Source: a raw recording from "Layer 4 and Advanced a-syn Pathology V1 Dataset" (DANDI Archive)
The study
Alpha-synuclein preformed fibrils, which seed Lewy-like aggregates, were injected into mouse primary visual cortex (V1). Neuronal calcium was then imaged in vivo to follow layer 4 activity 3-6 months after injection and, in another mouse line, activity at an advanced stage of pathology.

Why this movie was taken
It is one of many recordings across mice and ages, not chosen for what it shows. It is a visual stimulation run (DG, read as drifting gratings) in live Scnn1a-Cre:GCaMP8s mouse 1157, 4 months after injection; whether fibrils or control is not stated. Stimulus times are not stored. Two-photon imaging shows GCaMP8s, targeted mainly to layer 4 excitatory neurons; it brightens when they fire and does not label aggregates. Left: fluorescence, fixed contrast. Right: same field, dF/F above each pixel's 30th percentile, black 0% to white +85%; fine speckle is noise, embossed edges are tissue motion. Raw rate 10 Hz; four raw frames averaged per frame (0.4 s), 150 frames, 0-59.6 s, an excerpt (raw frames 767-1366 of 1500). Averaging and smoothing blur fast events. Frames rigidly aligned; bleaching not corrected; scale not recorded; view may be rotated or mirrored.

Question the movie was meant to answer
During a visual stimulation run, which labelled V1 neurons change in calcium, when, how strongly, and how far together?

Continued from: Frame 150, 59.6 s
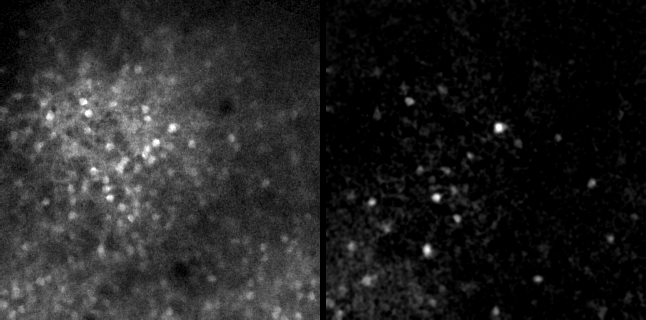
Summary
Layer 4 excitatory neurons receive thalamic visual input and share it through recurrent excitation, while inhibition and stimulus tuning limit which cells fire. GCaMP8s reports their spiking as a calcium rise. Here the network stays sparse, with at most about twenty of some 250 candidate somata clearly active at once, and the active set keeps changing. A handful of cells dominate at 0 s, and a different set is strong by 19.6–20.4 s. About twenty cells, many in the sparse tissue, are active together at 27.2 s and mostly fade by 27.6 s. One low-cluster neuron is saturated from about 33.2 to 36.0 s and then fades over several seconds. After a lull near 41 s, separated cells rise between 42.0 and 42.8 s but stop at different times. Distributed recruitment follows at 50.4 and 54.4 s, then a compact trio is near the top of the scale by 55.2 s and breaks up. At 59.6 s a cluster-flank neuron is at the top of the scale. Beneath this, the diffuse neuropil signal swings across the whole field, between about 19% below and 12% above its median, with a strongest period of 4.0 s. Through about 54 s its falls occur without loss of sharpness, so they are not focus shifts; near 57 and 59 s tissue structure does change.

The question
The movie answers this partly. Individual neurons in the dense cluster, the sparse tissue and the dimmer tissue change at identifiable times, for example at 0, 19.6, 33.2, 51.6 and 59.6 s. Strong responses reach at least +85%, but saturation hides their true peaks, and the drifting background makes weak ones uncertain. Events last from under a second to several seconds. Coordination is loose but real: soma onsets, even measured relative to the surrounding haze, cluster at a preferred phase of the 4-s cycle more than chance predicts, mostly as the diffuse signal recovers, while offsets are staggered. A period near 4 s is also the strongest in three of five other runs of this dataset and strongest in all six pooled, so a stimulus cycle is the likely source, with neuropil and a changing subset of somata following it. A cyclic brightness change could still contribute to the haze. Stimulus times would be needed to prove visual drive. Tuning, and any effect of fibrils, cannot be judged from one animal of unstated treatment.

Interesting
1. The field-wide signal repeats about every 4 s, but successive cycles recruit different somata, as a sequence of grating directions would. I am confident of the rhythm, moderately confident it follows the stimulus. Test with the stimulus log, blank-screen runs and a calcium-insensitive reference channel.

2. Two adjacent somata are active together at 0 s, but one is strong without the other at 14.0–18.8 s and the reverse holds at 48.8–51.6 s. They may share some inputs yet differ in tuning. I am confident they separate, and unsure why. Test with trial-aligned tuning curves and neuropil-corrected noise correlations.

3. Several neurons in one part of the sparse tissue, and a low-cluster soma, are active at 0 s and again around 49–53 s; the whole active pattern is more alike at those times than in the intervening half minute from about 20 s. This could be a recurring ensemble, perhaps recalled by a repeated grating. Confidence is low to moderate, with one clear return. Test recurrence across the full run against time-shuffled data and spontaneous recordings.

4. Some cells stay active far longer than GCaMP8s decay, including the 33.2 s neuron and the cell beyond the cluster's margin around 51.6–52.4 s. Sustained drive, arousal or altered excitability could cause this. I am fairly confident of prolonged calcium, less of its cause. Test with cell-attached recording, pupil and running measurements, and comparison of fibril and control mice with aggregate staining.

